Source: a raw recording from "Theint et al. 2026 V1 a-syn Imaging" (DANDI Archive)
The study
Thy1-jRGECO1a mice were injected in primary visual cortex (V1) with alpha-synuclein pre-formed fibrils, which seed aggregates like those of Lewy body dementias, or with a control solution, and imaged awake through a cranial window over the following months.

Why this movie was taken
It is one of many recordings of spontaneous or visually evoked activity. This one is 5 months after injection, with gratings; the file does not say which injection this mouse got. Awake, head-fixed; two-photon imaging of upper-layer V1. Left: fluorescence of jRGECO1a, a red calcium indicator that brightens in neurons and their processes when they fire; it does not report aggregates. Right: same field, dF/F against each pixel's 30th percentile in this clip, 0% black to +80% white, smoothed; faint flickering grain is photon noise. By protocol, gratings drifting in one of 8 directions were shown to the opposite eye for 1 s, with 3 s of gray between; onsets and directions are not in the file. Excerpt of 150 frames, 0 to 59.6 s, 0.4 s apart, each averaging 4 raw frames (10 Hz). Pixels 1.1 µm. Rigidly aligned; motion in depth and bleaching uncorrected; may be rotated or mirrored.

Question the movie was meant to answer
How does cortical alpha-synuclein pathology affect visually evoked neuronal activity? For this clip: which cells change brightness, and when?

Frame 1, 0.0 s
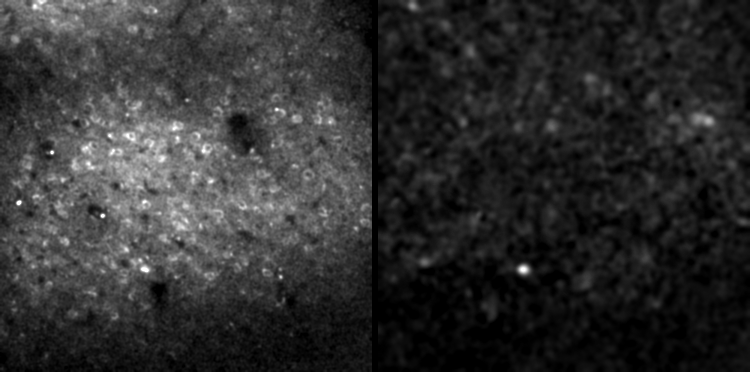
This is upper-layer visual cortex in an awake mouse, where Thy1-driven jRGECO1a labels mainly excitatory pyramidal neurons. Many cell bodies appear as rings because the indicator fills the cytoplasm and is largely kept out of the nucleus. The haze between them is neuropil, the dendrites and axons through which these cells are wired, and the dark gaps are probably blood vessels. When a V1 neuron spikes, calcium enters through voltage-gated channels and jRGECO1a brightens within tens of milliseconds; in V1 of Thy1-jRGECO1a mice the signal then halves in about 0.1 to 0.2 s (PMC6181368), so a burst can fade between two of these frames. In V1 generally, each neuron prefers certain orientations or directions, so each grating should recruit a sparse subset. The study asks whether alpha-synuclein aggregates, which can disturb synapses and excitability, alter that recruitment; neither aggregates nor this mouse's treatment can be read from the signal.

At this moment the network is mostly quiet. One neuron at the lower edge of the densely labelled band is strongly active, its high dF/F matching a bright soma in the raw image, and a close pair of cells on the far side of the large vessel is weakly raised. Several very bright compact spots show no dF/F rise, so their brightness is not evidence of firing now. With no stimulus timing, this activity could be spontaneous or evoked.

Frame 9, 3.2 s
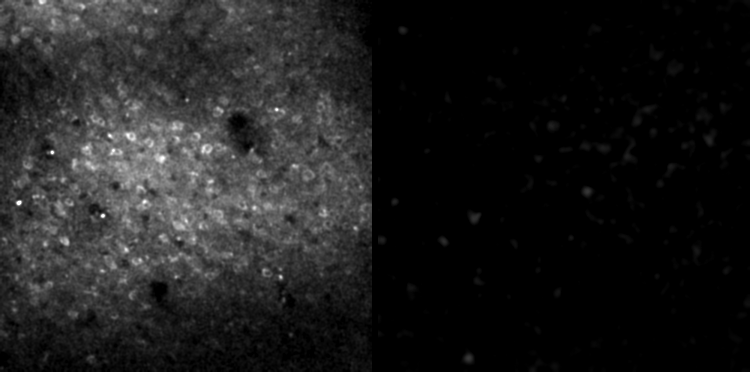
The network moves from scattered single-cell firing to its first joint response, which then gives way to a field-wide drop. The cell that was strongly active at the start has lost more than half its signal by 0.4 s and is gone by 0.8 s, as expected when a brief burst ends and calcium is pumped out. Different cells, including some across the large vessel, rise modestly around 1.2 s. From 2.0 s a spatially mixed set brightens: a soma in the sparse tissue above the dense band, one near the band's lower edge and one in the sparsely labelled lower margin start, a soma at the band's upper edge flashes at 2.4 s, and one in mid-band and one in the opposite upper region peak at 2.8 s. A 1 s grating could recruit such a tuned, intermingled set, but one occurrence cannot exclude spontaneous firing.

At 3.2 s neuropil fluorescence is about 12% below its 2.4 s level and the active somata darken with it. Somatic rings stay sharp, the vessel gap keeps its shape and the constant compact spots keep their brightness, so a focus shift or weaker illumination is unlikely. Calcium in the neuropil has probably fallen, through inhibition or loss of shared drive after the joint response; the movie cannot tell which.

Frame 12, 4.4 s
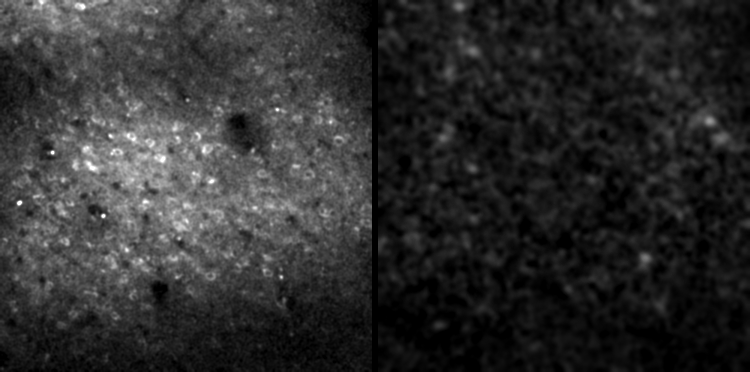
The network recovers from the field-wide drop and returns to sparse, low-level activity. Neuropil signal comes back across the field by 3.6 s, one frame after the dip, and keeps climbing to 4.4 s. The rings and compact spots look the same during and after the dip, so this is better read as neuropil activity lifting from a brief trough than as tissue moving back into focus. Thy1-jRGECO1a is fast enough to follow such a change within 0.4 s.

One soma on the near side of the large vessel stays faintly raised through the dip and at 3.6 s, then is lost in the background by 4.0 s, as expected once a little residual firing stops. Across the vessel, a patch of tissue is weakly raised from 3.6 s, and by 4.4 s two neighbouring cells stand out there, matching somata in the raw image. They have probably just fired, perhaps sharing local input. Another spot, toward the lower edge of the dense band, also rises at 4.4 s. No joint response like that at 2.0 to 2.8 s appears in this interval.

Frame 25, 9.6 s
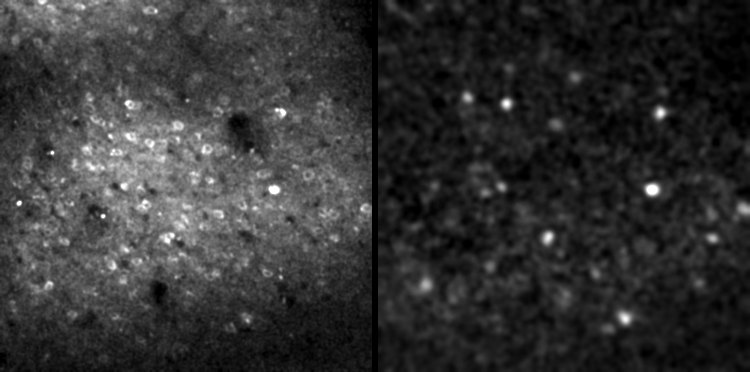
The network gives a second joint response and later a larger coactivation that does not keep the same rhythm. The pair seen at 4.4 s has faded by 5.2 s, when one soma in the dense band is active. At 6.0 to 6.4 s the lower-margin cell and the soma above the dense band, both part of the 2.0 to 2.8 s response, rise again, joined by a neuron past the vessel gap and one low in the field. Four seconds is the protocol's grating cycle, so this return of the same cells makes grating drive likely, and different partners would fit a different direction. Neuropil dips afterwards, at 7.2 s, less deeply than at 3.2 s and again without loss of sharpness.

By 9.2 to 9.6 s about ten widely spaced somata are clearly raised. The strongest, below the large vessel, was weakly raised at 7.6 to 8.8 s and is very bright by 9.2 s, so it has probably fired a sustained burst. A soma near the vessel has been active since 8.0 s, and another at the field's edge is already past its 8.8 to 9.2 s peak. This group builds over more than a second, with neuropil rising, before a 4 s beat is due at 10.0 s. Spontaneous or arousal-linked activity therefore fits it better than a grating.

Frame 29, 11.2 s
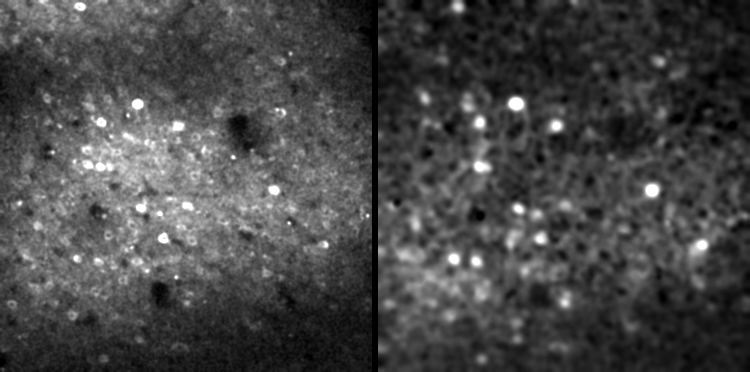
A third joint response replaces the coactive group, and then the tissue shifts in depth while activity surges. From 10.0 s, 4 s after the last response, the soma above the dense band fires again with a new set of cells, many low in the dense band and in the margins, while most cells raised at 9.6 s dim. One soma low in the dense band brightens abruptly at 10.4 s and stays bright at 10.8 s, so it probably kept firing. The neuron below the large vessel fades to a moderate level by 10.4 s and climbs again by 11.2 s, which suggests a new burst.

The plane moves during this surge: some small constant spots lose more than half their contrast at 10.0 to 10.4 s, the plane is near normal at 10.8 s, and at 11.2 s those same spots are brighter while others fall to about half, one leaving a dark hole in dF/F. The animal has probably moved. The cells raised at 10.8 s are thus the safest, and match the 4 s beat. At 11.2 s more than ten somata are very bright, most abruptly, and neuropil peaks near 25% above baseline, as a shared input or arousal could produce. Some newly bright cells may simply have entered focus, so the size of this recruitment is uncertain.

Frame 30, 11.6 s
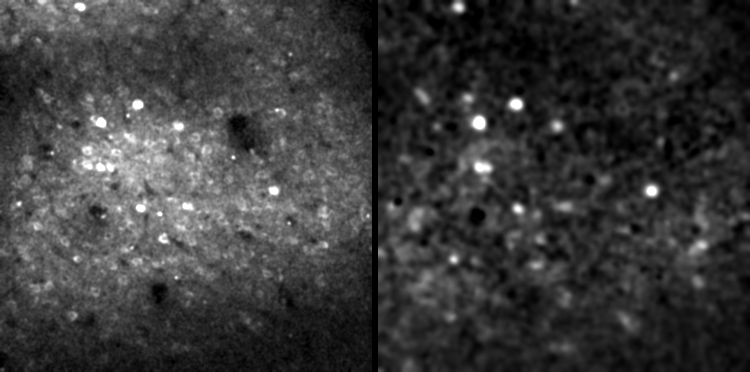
The coactive group is already splitting: some neurons hold or increase their calcium while many others fall, and the neuropil rise subsides. The soma at the upper edge of the dense band brightens further, and one of a touching pair below it is joined more strongly by its neighbour, so these cells probably kept firing after 11.2 s. The neuron below the large vessel stays high. In contrast, of two nearby cells low in the dense band, one drops almost to background and the other only partly; several others also dim.

The dark dF/F hole persists and the constant spots keep the same altered brightness as at 11.2 s, so the tissue has not returned to its usual plane but has also hardly moved within the displaced one. Cells moving in opposite directions in a plane that holds still are best explained by real differences in firing. The steepest losses are within reach of jRGECO1a, whose signal halves in 0.1 to 0.2 s in these mice (PMC6181368), so those bursts have probably ended. Neuropil falls from about 25% to 17% above baseline. This fits a brief shared drive followed by uneven firing; movement-linked arousal, added to the response that began at 10.0 s, is a plausible source.

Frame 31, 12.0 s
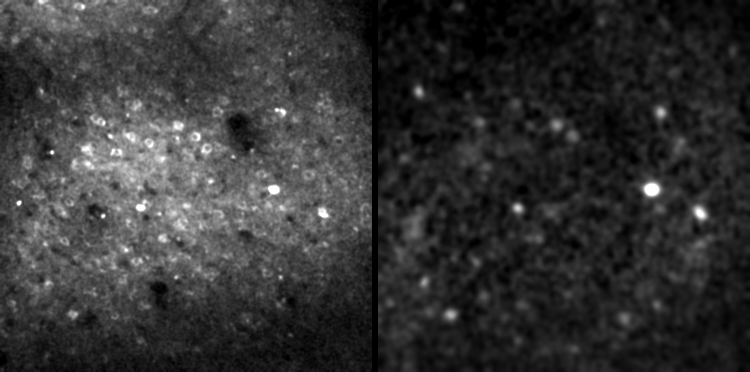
The tissue has returned to its usual plane, leaving a sparse active set that is easier to trust. The compact spot missing from the dark dF/F hole is back, other constant spots have recovered, and somata in the dense band again appear as crisp rings. At the same step, the soma at the dense band's upper edge, its bright neighbour and the touching pair below lose nearly all their signal, and the raised neuropil falls further. A burst could end and clear within 0.4 s, but several cells vanishing together exactly as the plane returns suggests that they lie mainly in the displaced plane. They may well have been firing there, yet dF/F taken against another plane cannot say how strongly.

The neuron below the large vessel stays very bright through the return, so sustained firing is likely there. One soma low in the dense band remains moderately raised. A cell beyond the vessel-side neuron and another near the lower edge are newly bright; they probably fired, either now or while out of focus.

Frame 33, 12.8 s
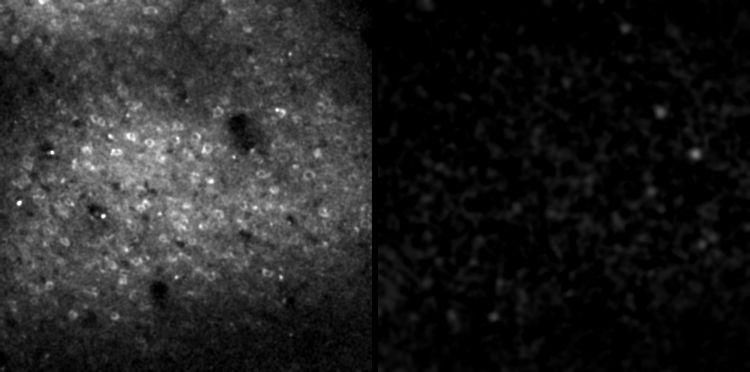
The network settles into a quiet state as the active neurons stop bursting and clear their calcium. The neuron below the large vessel, very bright at 12.0 s, falls to a moderate level by 12.4 s and is almost at baseline by 12.8 s, its soma now a dim ring. The indicator alone would fall faster than this, so the cell was probably still firing a little at 12.4 s. The second bright cell beyond it loses most of its signal in one step, as expected when a burst simply stops.

The cells do not all fall together. A soma across the vessel from the dense band, already raised at 12.0 s, peaks strongly at 12.4 s and then fades, so it probably fired a brief, later burst. A different soma nearby is modestly raised at 12.8 s.

Neuropil signal also sinks across the field, from about 14% above baseline to 3%, probably because shared input or arousal is waning. The constant compact spots and rings hold, so a focus change is unlikely to be the cause.

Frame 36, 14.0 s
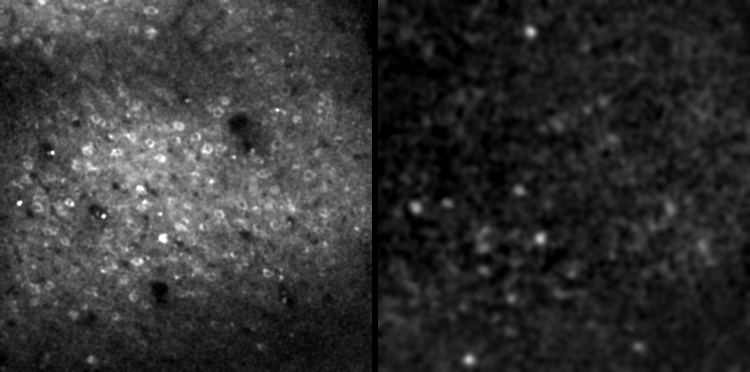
The network drops to its lowest level, then gives its fourth joint response. At 13.2 s dF/F sinks almost everywhere while somata stay sharply ringed and the compact spots keep their brightness, so the neuropil decline that began at 12.4 s has continued rather than the tissue moving. Most of the signal returns by 13.6 s, when only a couple of somata are modestly raised.

At 14.0 s, 4 s after the response at 10.0 s, a widely scattered set rises in one step. The strongest are the soma above the dense band, one low in the dense band and the lower-margin cell; two neighbours near the field's edge and one soma mid-band also rise, and neuropil rises with them. Several of these, including the soma above the band, the lower-margin cell, the mid-band soma and one of the field-edge pair, also fired together at 2.0 to 2.8 s. The constant spots are at their usual brightness, so the cells have not just entered focus. Repeated recruitment of the same cells on a 4 s beat is what gratings delivered every 4 s should produce, so visual drive is now the best explanation.

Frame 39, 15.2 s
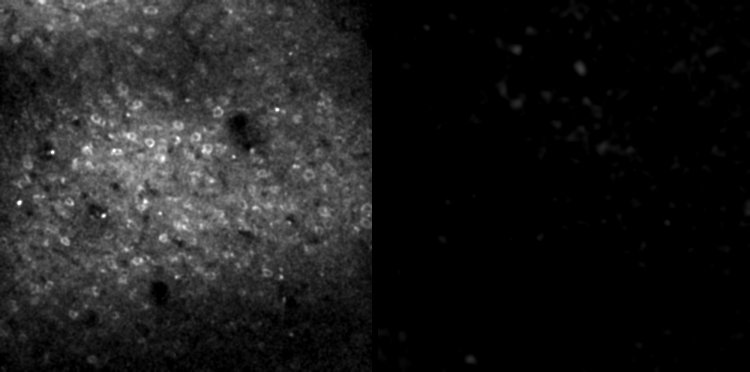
The joint response that began at 14.0 s unfolds as a staggered sequence of firing and then shuts down. A soma at the dense band's upper edge, near the vessel gap, brightens abruptly at 14.4 s, as a strong burst would produce, and is already dimmer by 14.8 s; it also flashed one frame late in the 2.0 to 2.8 s response. Of the two neighbours near the field's edge, the outer one fades while the inner one climbs until 14.8 s. The cell low in the dense band and the one in the lower margin stay raised throughout. Unequal timing does not argue against a grating, because cells differ in latency and in how they follow the drifting bars.

At 15.2 s dF/F collapses almost everywhere, neuropil included, and the active somata lose nearly all their signal at once. The rings and compact spots look as before, so depth shift does not explain it, and Thy1-jRGECO1a can lose this much in 0.4 s. Like the drops at 3.2 and 7.2 s, this one comes about 1.2 s after the cells began to respond, which fits a brief loss of drive or wave of inhibition once a 1 s grating has ended.

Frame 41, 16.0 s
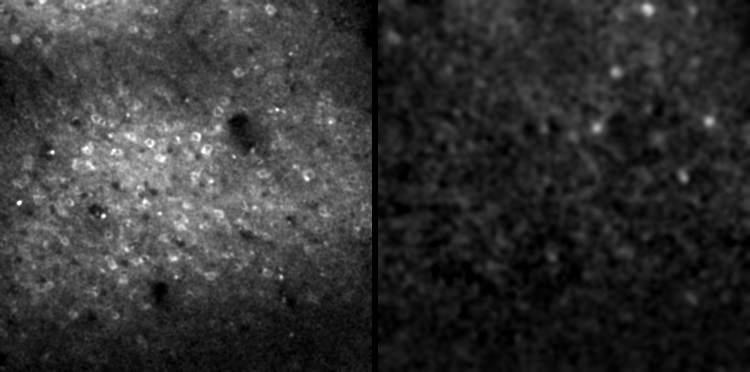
The network stays suppressed for about 0.8 s, then recovers with a small, scattered set of active neurons. The field-wide loss lasts through 15.6 s and neuropil returns everywhere within one step by 16.0 s, to about 12% above baseline. The constant spots and most rings are unchanged on both sides of the step, so this is better read as neuropil activity returning than as tissue coming back into focus; the changed look of a few rings may reflect the cells' own calcium.

About five somata now stand out. Two are across the large vessel from the dense band, one of them beside a ring already present at 15.2 s that has become brighter and more filled. Two lie in the sparser tissue above the vessel, and a weaker candidate sits at the vessel's edge. They have probably just fired. The cells active at 14.8 s are not among them, so their bursts had ended. This set appears midway between the 4 s beats, in the gray interval if the beat marks the gratings, so spontaneous firing fits it better than a tuned visual response.

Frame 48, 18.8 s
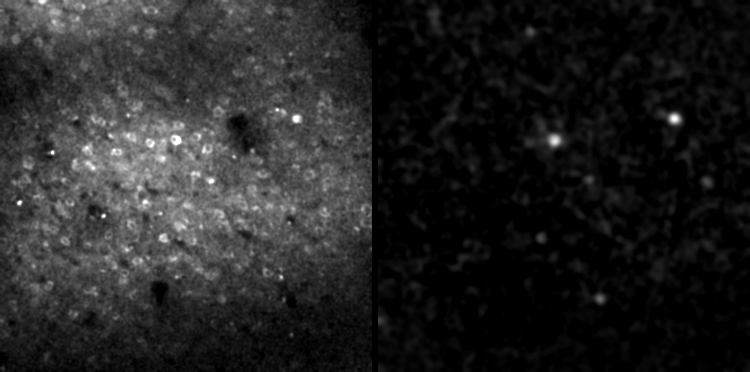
The network thins out to near quiet, then gives a fifth response on the 4 s beat, carried mainly by two neurons. Most of the cells raised at 16.0 s fade by 16.8 s, as expected once brief bursts end. The exception is the topmost soma in the sparser tissue: it brightens further at 16.4 s, dips, peaks again at 17.2 s and stays raised until 17.6 s, so repeated firing is likely there. A few other cells rise weakly in between, and by 17.6 s little else stands out.

At 18.0 s a soma past the vessel gap brightens abruptly, the soma above the dense band rises again more weakly, and at 18.4 s one within the band follows. The first and last stay bright at 18.8 s, so each probably fired throughout. The constant spots barely change, which argues against a focus shift. The onset lies 4 s after that at 14.0 s, and the vessel-side soma also fired at 6.0 s but not at 10.0 or 14.0 s, as a cell tuned to some directions would. A grating to which few of the imaged cells respond is therefore more likely than coincidence.

Neuropil signal falls at 18.8 s while both somata hold, the start of the decline that follows each of these responses.

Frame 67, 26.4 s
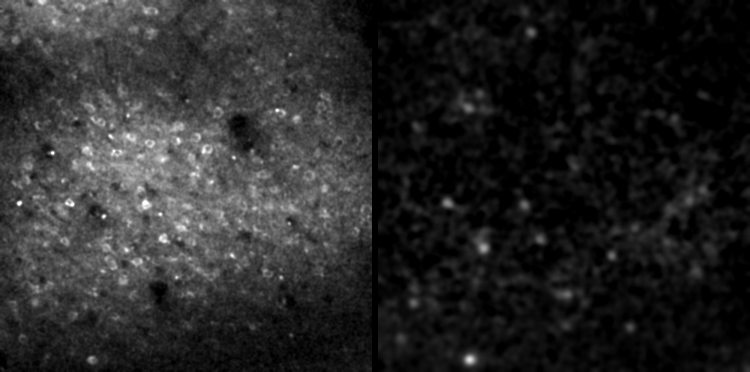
The network keeps its 4 s beat, with separate single-cell bursts in between. Both neurons that were bursting at 18.8 s are dark by 19.2 s, when neuropil sinks to its lowest level so far. At 20.0 to 20.4 s a soma in the sparser tissue above the large vessel and then one past the vessel fire strongly, well before the next beat, so these are probably spontaneous; both have faded by 21.2 s, when one cell near the dense band's lower edge is raised.

At 22.0 to 22.8 s a sixth, weaker joint response brings back the lower-margin cell, the cell low in the dense band and one near the band's lower edge, and neuropil dips again at 23.2 s. Little stands out at 24.0 and 25.2 s. At 26.0 s a seventh response starts, with the lower-margin cell strongest, the cell low in the dense band and two others nearby, and these remain raised at 26.4 s. Onsets at 2, 6, 10, 14, 18, 22 and 26 s, shared by partly overlapping cells, are hard to reconcile with spontaneous firing and match gratings shown every 4 s. The rings and constant spots change only slightly, so depth shift adds little.

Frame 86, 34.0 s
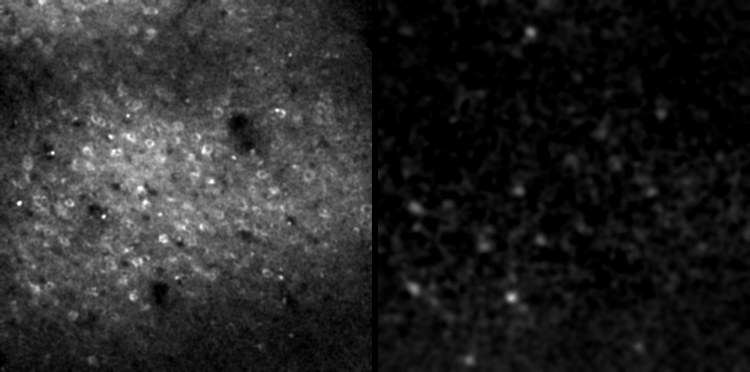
The network alternates between joint responses on the 4 s beat and near silence. The cells raised at 26.4 s are gone at 27.2 s along with almost all neuropil signal, which stays low to 27.6 s; rings and spots stay sharp, so this is another post-response trough. A soma at the field's edge is strongly active at 28.8 to 29.2 s, off the beat and probably spontaneous.

At 30.0 to 30.8 s a vessel-side neuron and three neighbours low in the dense band are bright, with the soma above the band again among the responders. Neuropil troughs at 31.2 s, and only one or two somata stand out until 33.2 s. At 34.0 s the next set appears, led by a cell near the lower edge, with the lower-margin cell returning weakly.

The soma above the band and one of the three low-band neighbours are raised at 26.4, 30.4 and 34.0 s, as broadly tuned cells would be. The 34.0 s set also contains most of the cells that opened the response at 2.0 to 2.8 s. Eight directions at 4 s each take 32 s, so the same direction has probably come round again. That is evidence for tuned visual responses, not just for a rhythm.

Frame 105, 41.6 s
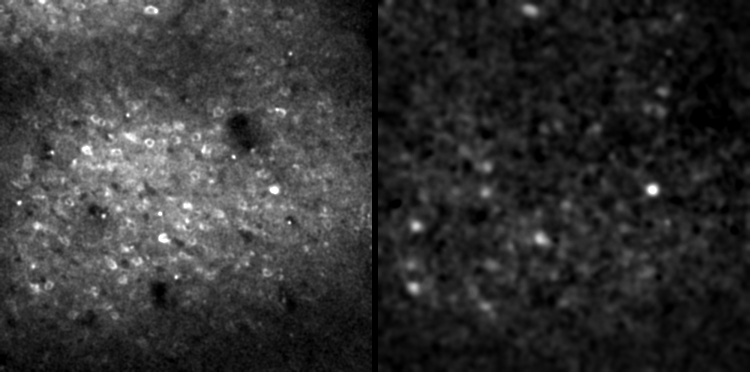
The network completes one beat, begins a second, and then enters a longer coactivation. The 34.0 s response grows until 34.8 s, when the lower-margin cell is strongest, and is nearly gone by 35.2 s with the neuropil trough. A soma in the sparse tissue above the large vessel fires a strong isolated burst at 36.8 s, and another leads at 37.6 s; both precede the beat and are probably spontaneous. At 38.0 to 38.4 s the next response arrives: the soma above the dense band returns with a cell low in the field, the two that also fired together at 6.0 s, 32 s earlier. Neuropil troughs at 39.2 s.

At 40.0 s, 2 s before a beat is due, the neuron below the large vessel is already very bright. It dips at 40.4 s and is bright again from 40.8 s, with one soma low in the field and one near the lower edge joining it at 40.0 s. These companions also rose with it at 9.2 s, so the same group has re-formed off the beat, perhaps driven by arousal. At 41.6 s several constant spots dim or vanish and others brighten, so the plane has shifted in depth, as it did at 11.2 s. The strongest cells at 41.6 s were bright or rising before it, but newer rises at the field's edge are less certain.

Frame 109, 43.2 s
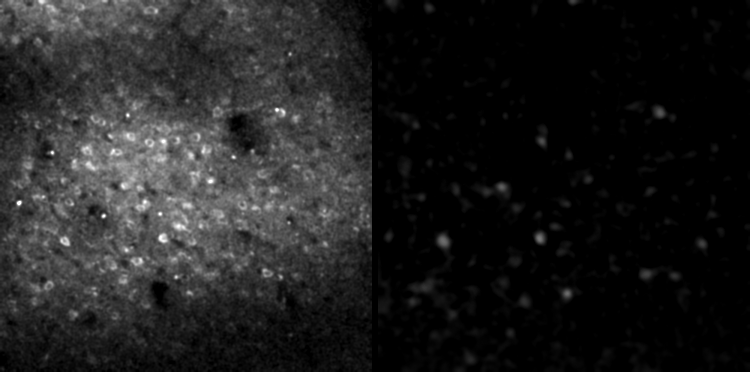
The network's coactive set turns over as a staggered sequence of bursts before the signal drops across the field. The neuron beyond the vessel dims at 42.0 s, brightens again at 42.4 s and is mostly faded by 42.8 s, so it probably fired a second burst. The lower of the two field-edge cells peaks at 42.0 s and fades quickly. Meanwhile the neuron low in the dense band climbs to its maximum at 42.4 to 42.8 s. The tissue stays partly displaced in depth, but this neuron and many of those recruited from 42.0 s also fired together at 10.0 to 10.8 s. Displacement alone would not reproduce a specific set 32 s later, on the beat, so the same grating direction has probably returned.

Two neighbours past the vessel gap are recruited in turn, one by 42.4 s and the other by 42.8 s, when several dense-band somata also rise. Neuropil is about 15% above baseline, its second-largest surge, so arousal probably adds to the visual drive.

At 43.2 s neuropil and nearly all active cells fall together while the rings stay sharp and the depth-sensitive spots barely change. This is the usual trough after a response, so ending bursts and lost drive explain it better than motion. A few somata remain faintly raised, consistent with residual calcium or a little continued firing.

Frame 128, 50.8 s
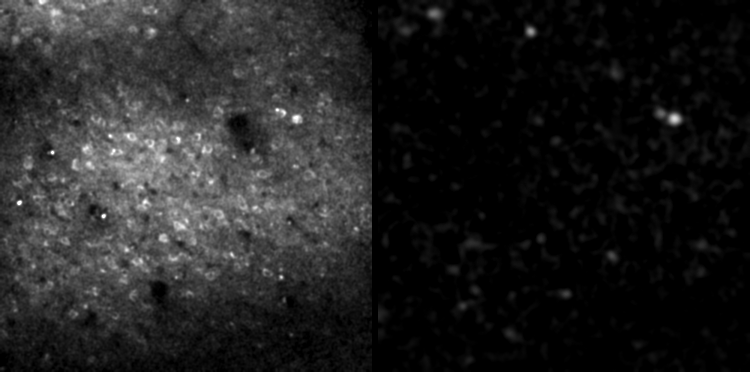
The network alternates between joint responses on the beat and isolated bursts. At 44.0 to 44.4 s the cells active at 43.2 s give way to a scattered set including a soma in the sparse tissue above the vessel, and at 44.8 s a single cell in the upper field fires the strongest burst of this stretch, fading by 45.6 s. These fall between beats and are probably spontaneous.

At 46.0 to 46.8 s the lower-margin cell, the cell low in the dense band, the soma at the band's upper edge and one near the field's edge fire with the soma above the band. This is nearly the set of 14.0 to 14.8 s, 32 s earlier. At 50.0 s the neuron past the vessel gap bursts strongly and stays bright to 50.8 s with the soma above the band, as in the response at 18.0 s. Each set thus returns after eight gratings, as direction tuning predicts. The vessel-side neighbour of that neuron is also raised at 43.2, 47.2 and 50.8 s, so it has probably fired repeatedly.

Neuropil sinks after the 46.0 s response and again, more deeply, at 48.8 to 49.2 s, just before a beat, so not every trough follows a grating. Constant spots step in brightness at 44.0 s as the tissue settles into a different depth, then hold, making the later bursts more credible.

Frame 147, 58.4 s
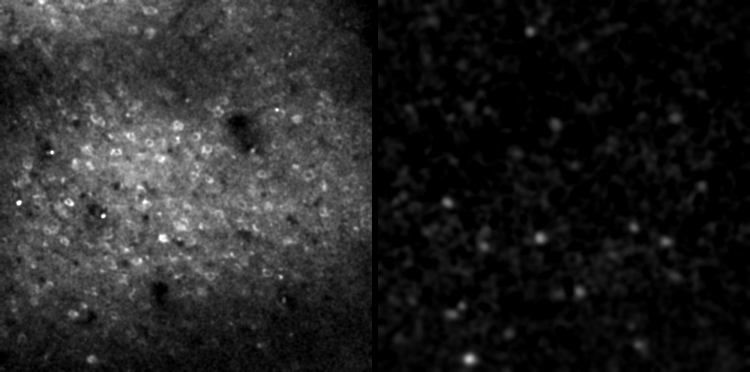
The network passes through two more cycles of sparse bursts and joint responses. The bright pair past the vessel is down by 51.2 s, as its calcium clears and neuropil dips. At 52.8 to 53.2 s one filled dense-band soma leads, and at 53.6 s the cell low in the dense band fires. From 54.0 to 54.8 s a weak joint response recruits the lower-margin cell, the soma above the band and one near the band's lower edge, much as the weak response did at 22.0 to 22.8 s. At 56.0 s a soma in the sparse tissue above the vessel is very bright, then is lost by 57.2 s, consistent with a short, strong burst between beats.

The next response begins at 58.0 s, on time, and at 58.4 s about ten somata are raised. The strongest are the lower-margin cell and one low in the dense band, with a field-edge soma and the soma above the band; the first three also led at 26.0 to 26.4 s, 32 s earlier. The soma above the band was also raised at 50.8 and 54.4 s: it has responded on every beat so far, whichever direction was shown, while its partners change. Such a mixture of broadly and narrowly tuned cells is normal for V1. The constant spots hold, so depth motion adds little here.

